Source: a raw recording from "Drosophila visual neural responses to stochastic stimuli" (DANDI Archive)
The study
The authors alter ion channel expression in single cell types of the fruit fly motion-detection circuit and ask how the timing of the inputs to the direction-selective T4 (light edges) and T5 (dark edges) cells relates to speed tuning. T4 receives excitation from Mi1 and Tm3 and inhibition from Mi4 and CT1.

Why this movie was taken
It is one of many recordings of neural responses to visual stimuli in control and manipulated flies, not selected for what it shows. A living female fly carries RNAi against the potassium channel slowpoke in Mi1 (Mi1_GC6f_sloRNAi). Mi1 neurons in the optic lobe express GCaMP6f (brighter when calcium rises), imaged by two-photon at 930 nm. One greyscale fluorescence panel. The clip covers 0-59.69 s in 195 frames, each averaging 4 raw frames (about 0.31 s), which blurs faster changes; timing assumes 13 Hz (the series header says 3 Hz, taken to be an error). Contrast is fixed, with 1 px smoothing and 2x enlargement. Stored frames appear already motion-corrected, so black margins and jumps may occur; bleaching is uncorrected. Horizontal stripes or uniform flicker are probably stray stimulus light. Stimulus identity and times, scale and orientation are not recorded.

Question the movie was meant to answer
Does GCaMP6f fluorescence in these Mi1 neurons change during the visual stimulus session, and if so where, when and how fast?

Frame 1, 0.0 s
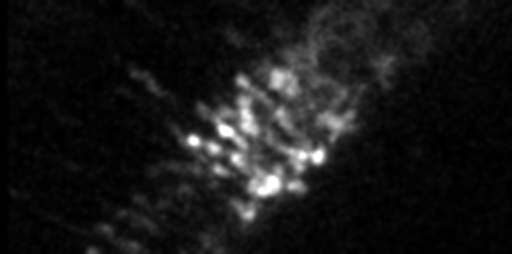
Mi1 neurons are columnar cells of the fly medulla, roughly one per visual column, so neighbouring Mi1s sample neighbouring points in space. From other work, photoreceptors signal to the lamina cell L1, which releases glutamate and inhibits Mi1 through a chloride channel. L1 hyperpolarises when light rises, which helps free Mi1 to depolarise, let in calcium and release acetylcholine onto T4 dendrites in layer M10. L1's synapse is not the whole story: Mi1 keeps its light responses when its own glutamate-gated channel is removed, and GABA contributes (PMC6845231). At T4, Mi1's timing relative to Tm3, Mi4 and CT1 helps set speed tuning. Slowpoke is the calcium-activated BK potassium channel, which normally helps repolarise membranes. Knocking it down in Mi1 could therefore change how large or long its responses are, although this clip alone has no control for comparison.

Here Mi1 cells appear as roughly parallel, slender neurites carrying bulbous swellings, crowded into one oblique patch, as expected for repeated columns with arbors and presynaptic terminals at set depths. Which medulla layer this is cannot be assigned, since orientation is unrecorded. GCaMP6f fluorescence is strong in a few swellings at the patch margins and weak in the thin neurites. A single frame cannot separate higher calcium from more indicator, thicker processes or better focus, so this is a baseline rather than evidence of a response.

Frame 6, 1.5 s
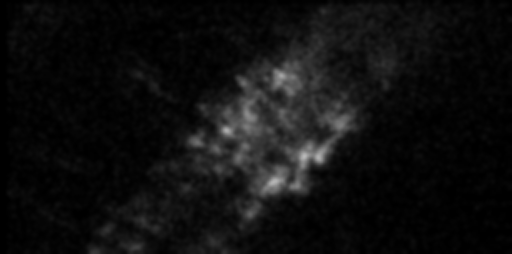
Mi1 calcium probably fell by about half across the central columns by 1.5 s, after holding fairly steady for 0.9 s apart from a dip of about a fifth, and recovery, at 0.6 s. GCaMP6f dropped in the bright swellings, the thin neurites and the columns just beside the patch, whereas the more distant flank columns changed by only about a tenth. A fall shared by many columns is what Mi1 would do if light dropped over them at once: L1 would depolarise and release glutamate, and Mi1 would be inhibited and stop admitting calcium. GCaMP6f can decay over a few hundred milliseconds, so the speed is plausible.

Movement of the brain contributes too. At 1.2 s the parallel neurites blur throughout the field, and by 1.5 s the swellings along one margin form a different, zigzag outline, which calcium loss alone should not do. Loss of focus, however, would be expected to dim the flank columns as well, and they nearly hold. Calcium loss is therefore probably the larger part, though nothing here reveals an effect of slowpoke knockdown.

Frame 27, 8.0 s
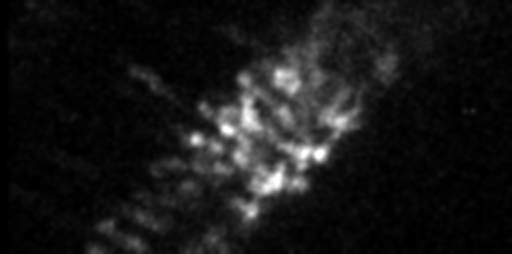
Mi1 calcium probably fell low and then rose in several short pulses, not one slow climb. Central GCaMP6f sank to 2.8 s, more than doubled for about one frame at 3.4 s, partly recovered by 4.6-4.9 s and fell again at 5.8 s. It then more than tripled within about 0.6 s to a peak at 6.5 s, slipped by 7.1 s, wavered and stood high again at 8.0 s. The same swellings stay recognisable throughout. From 2.5 to 5.8 s those facing the long neurites and the large marginal cluster keep more signal than the upright central arbor, so columns were not driven equally.

Flank columns respond on their own schedule. At 4.3-4.6 s one flank swelling brightens nearly threefold together with the long neurite leading toward it, as expected if a single Mi1 depolarised along its length, while the centre stays modest. At 7.7 s several other flank columns rise about 1.6- to 2-fold just as the centre dips. Stray light could not pick out single columns. Light reaching different receptive fields, freeing each Mi1 from inhibition, could do so, but the stimulus is unknown and slowpoke's part needs a control.

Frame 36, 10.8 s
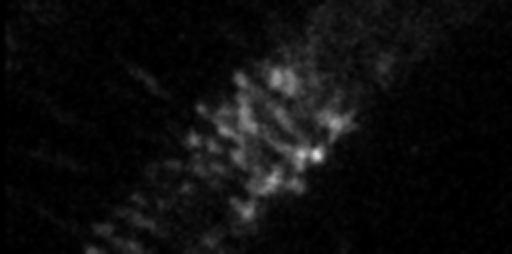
Mi1 calcium in the central columns probably peaked at 8.3 s, eased, surged again and then fell well below either peak. GCaMP6f dims by about a third by 8.9 s, jumps within one frame at 9.2 s in the central swellings, the slender neurites joining them and the slender neurite outside the patch, then declines through 10.5 s and drops by about another third by 10.8 s. The quick rebound points to repeated short responses. A release from inhibition, L1's included, could drive each one, though the stimulus remains unknown.

The distant flank columns follow a different course: still bright at 8.0 s, they return near their usual level by 8.6 s while the centre remains high, and they do not share the 9.2 s surge. That argues for local Mi1 responses over stray light. The final drop, within about 0.3 s, suggests calcium can clear quickly despite slowpoke knockdown, but without a control it does not show normal repolarisation. Small focus shifts may contribute, since neurites look sharper around 8.9-9.2 s than at 10.8 s. The brightest swelling at the patch margin stays comparatively bright, perhaps through higher resting calcium or more indicator.

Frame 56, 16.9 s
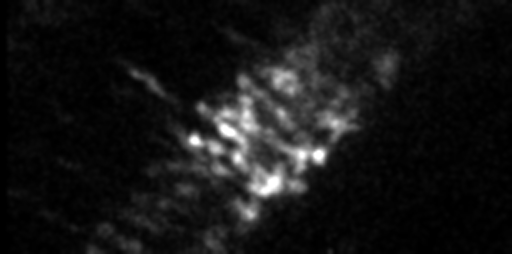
Calcium in the central Mi1 columns stayed mostly low for about 5 s, then more than tripled within about 0.6 s, probably as those cells were freed from inhibition and depolarised. GCaMP6f sank to a low at 12.6 s, lifted modestly at 12.9-13.8 s, dipped at 14.2 s, made a small peak at 15.1 s and sagged again to 16.3 s. That small peak was uneven: the upright central arbor and the slender neurite outside the patch nearly doubled, while the swellings facing the long neurites gained less. By 16.9 s everything central had climbed sharply, most of all those neurite-facing swellings and the large cluster on the opposite edge. The slender neurite brightened too, as it would if depolarisation spread through the cell.

The distant flank columns stayed level, which again argues against stray light and fits receptive fields that saw different light. A marginal arbor was faint from 14.2 to 16.3 s and regained its shape at 16.9 s; calcium explains that, but the tissue was slightly displaced at 16.3 s, so refocusing may add to the rise. Without stimulus times or a control it cannot be tied to a light step or to slowpoke loss.

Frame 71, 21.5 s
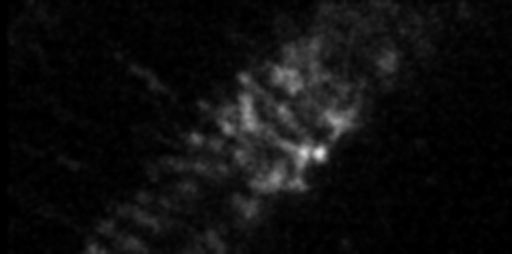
The central Mi1 columns probably went through another full calcium cycle, with their drive withdrawn, restored and withdrawn again. GCaMP6f falls from its 16.9 s peak by 17.8 s, stays modest at 18.5 s, climbs to a similar peak at 19.7-20.0 s, dips by 20.6 s, partly rebounds at 20.9 s and drops by more than half by 21.5 s. The same swellings brighten at both peaks, as expected if the same cells respond repeatedly.

Columns differ in timing. Those bordering the patch more than double between 18.5 and 20.0 s, their strongest response so far, yet are back near baseline by 20.6-20.9 s, when the central swellings are still fairly bright and rising again. The more distant flank columns stay level throughout, even as the centre dims at 21.5 s. Neighbouring receptive fields seeing different light could explain this, and stray light could not easily do so; slight defocus may deepen the last drop. Two adjoining swellings on the margin away from the long neurites keep the most signal, perhaps from higher resting calcium or more indicator. Recovery within a second or so again shows no obvious calcium trapping, but slowpoke's contribution needs a control.

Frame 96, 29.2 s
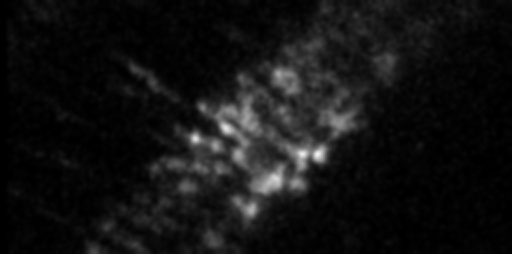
Central Mi1 columns probably stayed quiet apart from one selective pulse, then were driven several times, with calcium falling between responses. GCaMP6f drops to 21.8 s and stays low until 23.7 s, when the swellings facing the long neurites and the large marginal cluster roughly double while the upright arbor and marginal pair stay dim. Those responding parts line up across the patch in the neurites' direction, as expected if they belong to the same columns. After a deep low at 24.6-25.5 s, peaks come at 26.5, 28.3 and 29.2 s, separated by sharp dips at 27.1 and 28.9 s, so this is no plateau. Light repeatedly freeing these cells from inhibition could produce it.

Recruitment is staggered. The neurite-facing swellings and the slender neurite outside the patch lead at 26.5 s, whereas columns just beside the patch build up later and are strongest at 29.2 s; distant flank columns stay level. The slender neurite dips and recovers with the swellings, so it gives no sign of separate calcium clearance. The tissue was displaced at 24.3-24.6 s, which may deepen that low. The marginal pair also dims and recovers, so its brightness is a higher baseline, not unresponsiveness; slowpoke's role needs a control.

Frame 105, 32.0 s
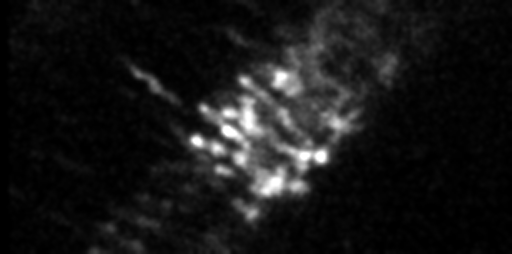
Central Mi1 columns probably received a brief pulse of drive, lost it, and were then driven more strongly. GCaMP6f changes little at 29.5 s, rises at 30.2-30.5 s, falls by nearly half by 31.1 s, starts back at 31.4 s in some arbors and roughly doubles from its low by 32.0 s. Such reversals show that calcium can fall substantially within about 0.6 s despite slowpoke knockdown; whether that is normal needs a control.

At 32.0 s swellings on both margins brighten together, along with a neurite crossing between them that was faint at 31.1 and 31.4 s and the slender neurite outside the patch. This fits calcium rising throughout the same cells, though sharper focus may help. Neighbouring columns do the opposite. Columns just beside the patch brighten again by 31.4 s, then lose about half their signal as the centre surges. The adjoining V-shaped arbor, which had peaked with the 30.2 s pulse, eases from 31.4 to 32.0 s. Light reaching neighbouring receptive fields at different times, or surround inhibition, could produce that opposition; uniform stray light could not.

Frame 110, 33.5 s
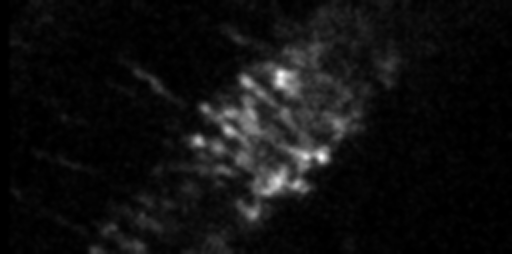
Central Mi1 columns probably lost part of their drive right after the 32.0 s peak, and some were briefly driven again before calcium drained further. GCaMP6f falls by about a quarter by 32.3 s. At 32.6 s the marginal pair, the upright central arbor, the large upper swelling, the crossing processes and the slender neurite regain some 10-20%, while the swellings facing the long neurites and the large marginal cluster do not. The signal then drifts down to a little over half the peak by 33.5 s, with the same swellings in place.

The rebound follows columns: the pair, upright arbor and crossing processes line up in the neurites' direction, so weak renewed drive to those cells is likelier than a focus change. The overall fall is uneven too. The neurite-facing swellings lose about half their signal, whereas the pair and the large upper swelling keep more, in keeping with their higher baseline. The distant flank columns hold steady, so the loss is local to the centre. The slower tail could reflect indicator decay, residual drive or slowed repolarisation after slowpoke knockdown, which a control would have to separate.

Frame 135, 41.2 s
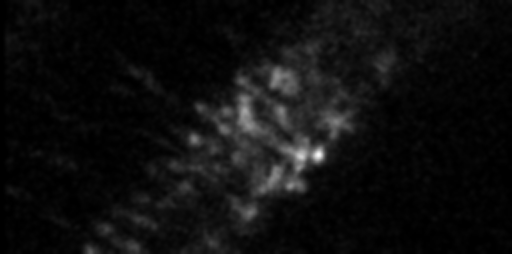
Central Mi1 columns probably went through a series of short responses, the last nearly as strong as the 32.0 s surge. GCaMP6f dips at 34.2 s and peaks at 35.4, 36.3-36.9, 38.2 and 40.6 s, with dips at 35.7, 37.2 and 38.8 s. At 35.4 s the neurite-facing swellings double within one frame, and at 40.6 s most central swellings reach about nine-tenths of their 32.0 s brightness. Repeated release from inhibition could drive these. By 41.2 s the signal has collapsed, with the neurite-facing swellings halving in the last 0.3 s, so calcium can clear quickly; whether slowpoke loss changes that is untested.

Cells differ in timing. At 36.0 s the swellings facing the long neurites and the large marginal cluster recover while the upright central arbor still lags, joining by 36.9 s. The V-shaped arbor, which eased during the 32.0 s surge, responds most at 38.2-38.5 s. Flank columns hold while the centre fades at 41.2 s, which argues against stray light. The tissue slid sideways at 33.8-35.1 s and returned, so the early dips are less secure. A star-shaped marginal arbor dims with its neighbours at 41.2 s, as a calcium signal should.

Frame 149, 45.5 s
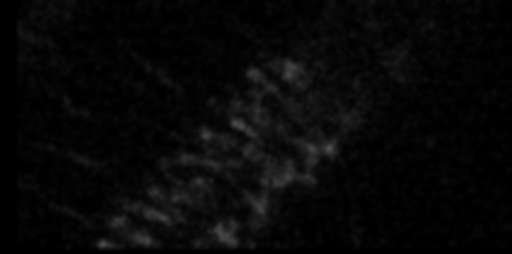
Central Mi1 columns probably had a few weak, brief responses and then fell to their quietest level so far, although brain movement accounts for part of this. GCaMP6f shows small rises at 41.5 and 42.5 s with a dip at 42.2 s, and the V-shaped arbor joins both. It drops by 43.4-43.7 s, about doubles at 44.0 s and falls again by 44.9 s. The 44.0 s rebound fills swellings on both margins, the neurites crossing between them and the slender neurite outside the patch, as expected if whole cells depolarise on release from inhibition. The dim frames at 43.4 and 44.9 s are blurred and the tissue is displaced at 43.7 and 44.9-45.5 s, so the swings may be exaggerated.

From 43.7 s a thin line replaces the star-shaped arbor, a sign of a slightly different depth. By 45.5 s the central swellings are faint and partly redrawn even after allowing for the sideways shift, while the flank columns keep their usual brightness and a neighbouring arbor sharpens. That opposition favours a real central loss, but a tilt or depth shift could also produce it, so it is weaker evidence for different receptive-field input than earlier examples.

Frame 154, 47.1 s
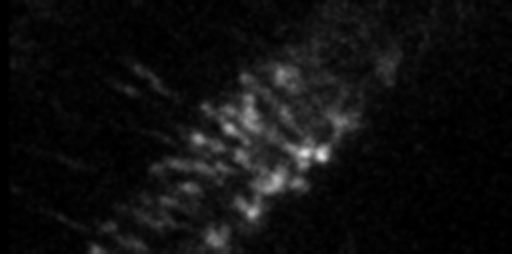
Central Mi1 columns probably regained drive, with neighbouring columns recruited at different times. GCaMP6f rises by 45.8-46.2 s in the marginal pair, the upright central arbor, the large upper swelling and the slender neurite outside the patch. Most of these ease at 46.5-46.8 s and climb again by 47.1 s. The swellings facing the long neurites, the large marginal cluster and the V-shaped arbor instead build up steadily from frame to frame. Columns beside the patch gain mainly at 46.8-47.1 s, when the arbor beyond the V also doubles, one of its strongest responses so far. Light freeing successive columns from inhibition could produce this order, but the stimulus is unknown.

The more distant flank columns stay level throughout, which argues against stray light. Brain movement still contributes: the tissue is displaced again at 46.5-46.8 s and the pair blurs together at 46.8 s before separating crisply at 47.1 s. Sharper focus therefore probably inflates the final rise in the pair, although the arbor beyond the V brightens before that sharpening. Nothing here isolates an effect of slowpoke loss.

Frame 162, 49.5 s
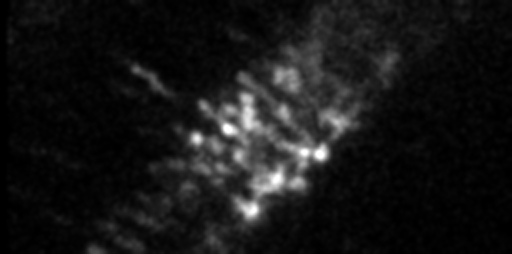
Central Mi1 columns probably lost their drive, regained some, and were then driven together in a surge strongest in the V-shaped arbor. GCaMP6f holds fairly high at 47.4 s, sinks to a low at 48.0-48.3 s and partly rebounds by 48.6 s, mainly in swellings facing the long neurites, the large marginal cluster, the V-shaped arbor and the columns beside the patch. At 49.2 s those mostly hold, while the elongated central arbor is dim. The centre then gains about 70% within one frame at 49.5 s, along with the crossing neurites and the slender neurite outside the patch, as expected if whole cells depolarise on abrupt release from inhibition.

The V-shaped arbor eased during the 32.0 s surge but now reaches its highest level so far, while the neurite-facing swellings stay below their earlier peaks, so which columns respond most varies between events, perhaps with the light pattern. Columns beside the patch do not gain at 49.5 s, the arbor beyond the V dims slightly and the flank columns hold, which argues against stray light. Outlines stay in place, so calcium dominates. Slowpoke's contribution remains untested.

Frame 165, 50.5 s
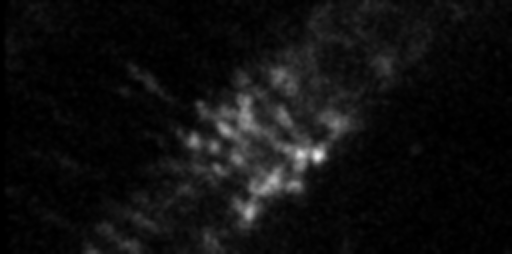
Central Mi1 columns probably lost much of their drive soon after the 49.5 s surge, and calcium fell by over a third within a second without a new response. By 49.8 s GCaMP6f has already fallen by about a third in the V-shaped arbor and the neurite-facing swellings and by about a quarter in the large marginal cluster and the slender neurite outside the patch. The upright central arbor, the large upper swelling and the marginal pair almost hold. The upright arbor and slender neurite then fade clearly by 50.2 s, and nearly every central part is dimmer by 50.5 s. Inhibition returning to different columns at slightly different times could stagger the loss.

The order again follows columns: the swellings facing the long neurites fall with the large cluster in line with them, and the upright arbor stays up with the pair in line with it. The pair keeps the most signal, in keeping with its higher baseline. Flank columns stay level, so the loss is local rather than fading light. Slight blurring at 50.2 s may add a little. The gradual decay could reflect indicator kinetics, residual drive or slowpoke loss.

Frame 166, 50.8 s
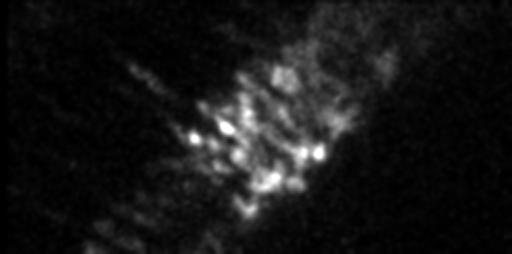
Central Mi1 columns were probably driven again almost as soon as their calcium had drained. Between 50.5 and 50.8 s, within one averaged frame, GCaMP6f nearly doubles on average across the central swellings. The two swellings facing the long neurites and the large upper swelling more than double, the large marginal cluster and the upright central arbor gain about 70%, and the slender neurite outside the patch gains over half. The marginal pair, which started higher, and the V-shaped arbor gain less. Renewed release from inhibition could do this, and a rise this fast fits the earlier surges.

The distant flank columns hold and the columns beside the patch change little, so the change is local and stray light is unlikely. The tissue barely moves between these frames and its sharpness is similar, so refocusing is not needed to explain the rise. Crossing neurites do become more distinct, as they would if calcium rose along whole cells. The V-shaped arbor, which led the 49.5 s surge, now gains least, so the columns recruited differ even between surges about a second apart. Whether slowpoke loss eases such quick re-excitation needs a control.

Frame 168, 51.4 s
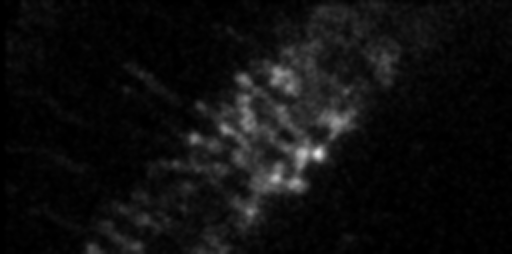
Central Mi1 columns probably lost their drive within about 0.3 s of the 50.8 s rebound, making it a short pulse rather than a plateau. By 51.1 s GCaMP6f has dropped by about a third in the two swellings facing the long neurites, the large marginal cluster and the V-shaped arbor, and the upright central arbor falls nearly as much. Outlines are still in place, so calcium loss is the better explanation, as expected if inhibition returned. By 51.4 s the central signal has fallen by more than half within 0.6 s, so slowpoke knockdown does not prevent quick recovery here; whether it slows recovery at all needs a control.

The neurite-facing swellings lose most, over 60%, whereas the marginal pair keeps about two thirds of its signal and the star-shaped arbor about four fifths. Different timing of input to those columns, or the pair's higher baseline, could explain that. At 51.4 s the V-shaped arbor loses an arm and the upright arbor breaks into beads, so a small focus shift may contribute. The flank columns hold, so the loss is again mostly central, and fading stray light is unlikely.

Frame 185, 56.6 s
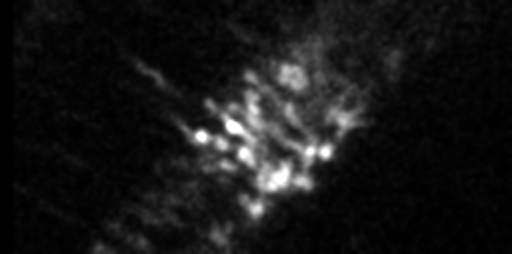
Central Mi1 columns probably lost drive, received weak pulses confined mainly to some cells, and were then driven together in one of the strongest surges so far. GCaMP6f sinks to about 53.2 s, rises to a modest peak at 54.5 s, dips at 54.8 s, makes a smaller second peak at 55.1-55.4 s and fades by 55.7 s, before roughly tripling by 56.6 s. The neurite-facing swellings then reach their highest level of the clip so far, so neither bleaching nor failing cells explains the quiet spell.

The 54.5 s pulse builds in the swellings facing the long neurites, the large marginal cluster and, more weakly, the slender neurite outside the patch. Meanwhile the star-shaped and V-shaped arbors dim by 54.2 s, so neighbouring columns may have seen different light. At 56.6 s both arbors join, along with the crossing neurites, a process leading into the outermost swelling and the arbor beyond the V, as expected if whole cells depolarise on release from inhibition. Distant flank columns gain little, which argues against stray light. The brain shifts sideways from 55.7 s, and sharper focus may inflate the surge; slowpoke's contribution remains untested.

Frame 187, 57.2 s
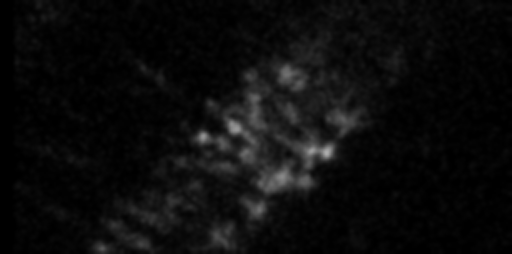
Central Mi1 columns probably lost their drive right after the 56.6 s surge, and more than half of the signal cleared within about 0.6 s, as expected if inhibition, L1's included, returned promptly. By 56.9 s GCaMP6f has already dropped by about a third in the large marginal cluster and the marginal pair and by over 40% in the upright central arbor and the slender neurite outside the patch. The two brightest swellings facing the long neurites lose only about a quarter until then and fall steeply by 57.2 s. Their columns may have kept drive slightly longer, although clipped brightness at the peak could hide an earlier loss.

The marginal pair falls less in the second step than other swellings, settling toward its higher baseline. Flank columns hold, so the loss is again central rather than fading stray light. Most swellings keep their arrangement, which favours calcium loss, but the tissue is still displaced and some crossing neurites blur by 57.2 s, so defocus may deepen the fall. Such rapid decay again gives no sign of greatly prolonged responses after slowpoke knockdown, though only a control could exclude subtler slowing.

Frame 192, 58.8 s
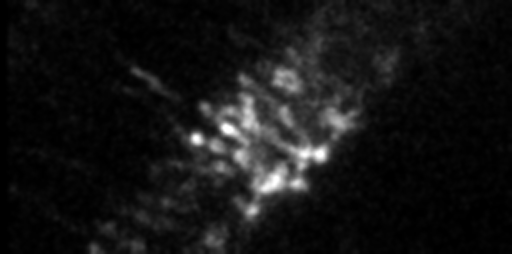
Central Mi1 columns stayed quiet for about a second after losing drive, and were then probably released together from inhibition into another strong surge. GCaMP6f eases at 57.5 s in the swellings facing the long neurites, recovers slightly at 57.8 s and reaches a low at 58.2 s. Several flank columns and the arbor beyond the V instead brighten for one frame at 57.5 s, flank columns by about a quarter on average, so those columns probably received input the centre did not. The field is softer at 58.2 s, so brain movement may deepen that low, and the rise at 58.5 s may be partly refocusing.

The step to 58.8 s is good evidence for calcium. Outlines already clear at 58.5 s stay in place while swellings on both margins, the large marginal cluster, the crossing neurites and the slender neurite outside the patch brighten by roughly half or more, as expected if whole cells depolarise. Flank columns gain little and stay below their 57.5 s level, which argues against stray light. Following the 56.6 s surge by only about 2 s, this shows the cells can recover and respond again quickly despite slowpoke knockdown; whether that is normal needs a control.

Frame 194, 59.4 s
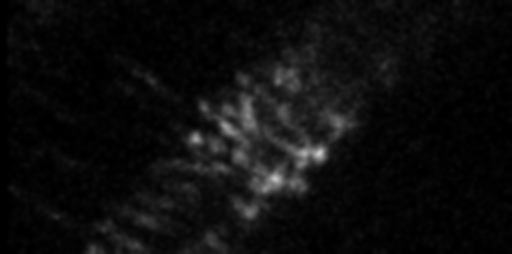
Central Mi1 columns probably lost their drive right after the 58.8 s surge, with calcium falling by about half over 0.6 s as inhibition returned. By 59.1 s GCaMP6f has dropped most in the brightest swellings facing the long neurites, the large marginal cluster and the V-shaped arbor, each by about a quarter. The marginal pair, the upright central arbor, the large upper swelling and the slender neurite outside the patch lose less, then fade by 59.4 s. This resembles the order after 49.5 s but not after 56.6 s, when the slender neurite and upright arbor dropped early, so columns probably lose drive in an order set by the input rather than by a fixed clearance rate.

Flank columns hold in both frames, so fading stray light is unlikely. Focus changes little, so calcium loss is the simpler explanation for the second step as well. This is another short, mainly central response, and slowpoke's contribution is still unresolved without a control.

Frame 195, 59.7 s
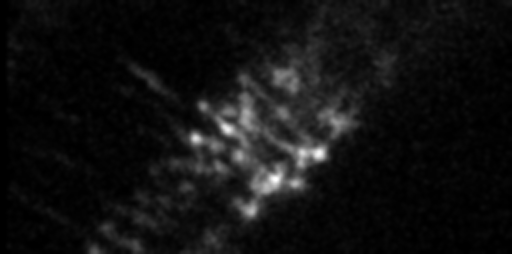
Central Mi1 columns were probably driven again within about 0.3 s of their calcium falling. GCaMP6f climbs by about half in the two swellings facing the long neurites and the large marginal cluster, by about a third in the marginal pair and upright central arbor, and by two thirds in the slender neurite outside the patch and the V-shaped arbor, as expected if whole cells depolarise on renewed release from inhibition. The gain is therefore widespread, though not uniform.

The tissue barely moves between these frames and its sharpness is similar, so refocusing is not needed to explain the rise, although some horizontal neurites beside the patch look more broken up. Columns beside the patch also gain, by about a third, and the distant flank columns by roughly a tenth, far less than the centre, so stray light is unlikely to account for it. The clip therefore ends during a partial rebound, well into a recording that continues beyond it, and the peak and decay of this response, where slowpoke loss might show, go unseen.

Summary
From other work, Mi1 depolarises when brightening reduces L1's inhibitory glutamate release, although other inhibitory inputs share this job (PMC6845231), and then releases acetylcholine onto T4. Here, calcium in the central Mi1 columns probably rose and fell repeatedly in brief pulses. GCaMP6f was low at 2-6 s apart from a pulse at 3.4 s, peaked at 6.5, 8.3 and 9.2 s, and peaked again at 16.9, 19.7-20.0, 26.5, 28.3, 30.2 and 32.0 s with sharp dips between. More peaks came at 35.4, 36.9, 38.2 and 40.6 s, then a weak spell with its lowest point at 45.5 s, then 47.1, 49.5, 50.8, 56.6 and 58.8 s and a partial rebound at 59.7 s. Beneath these pulses the centre waxed and waned about every 10 s. Many peaks lost much of their signal within 0.3-0.6 s. The 56.6 s peak matched the opening brightness in the neurite-facing swellings and large cluster, so responsiveness did not run down. Brain movement probably exaggerated some lows, especially 1.5 and 45.5 s. Release from inhibition is my inference, since no stimulus was recorded.

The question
Yes for change, unproven for cause. GCaMP6f changes two- to fourfold in the central swellings, their connecting neurites and the large marginal cluster. Rises took from one averaged frame (0.3 s) to about 0.6 s in the clearest cases, and major falls often 0.3-0.6 s, though indicator kinetics and averaging limit these estimates. The best evidence is 31.4-32.3, 49.2-49.8, 50.5-51.1 and 58.5-59.1 s, where outlines largely stay put and distant flank columns do not follow. Flank columns change rarely, at 4.3 and 7.7 s. Without stimulus times these changes cannot be called visual responses. Irregular pulses would suit a stochastic stimulus, and two other slowpoke-knockdown flies also show a rhythm near 10 s. Neither of two control flies shows one convincingly, but one has falls about as fast as these, so no slowing from slowpoke loss is evident. Unmatched stimuli forbid a firmer conclusion.

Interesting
First, activity is organised by column. The swellings facing the long neurites rise and fall almost in step with the large cluster across the patch, and the upright arbor with the marginal pair; the first group responds largely alone at 23.7 s. At 4.3 s a single flank swelling brightens with the long neurite leading toward it. I am fairly sure these are columns, and perhaps single Mi1 cells; sparse labelling and receptive-field mapping would test it.

Second, the rhythm near 10 s could be a stimulus alternating about every 5 s, slow network activity or partly movement, since the brain shifts sideways near 24, 34, 45 and 56 s. It is already present in the first 22 s, with little sideways movement. Confidence in the rhythm is moderate and in its cause low; stimulus times would settle it.

Third, the marginal pair keeps a higher baseline between surges (21.5, 51.4 s), and recruitment varies: the V-shaped arbor eased at 32.0 s but peaked at 49.5 s. Resting calcium, indicator level and input pattern could each contribute. Repeating identical flashes with a calcium-insensitive marker would separate them.

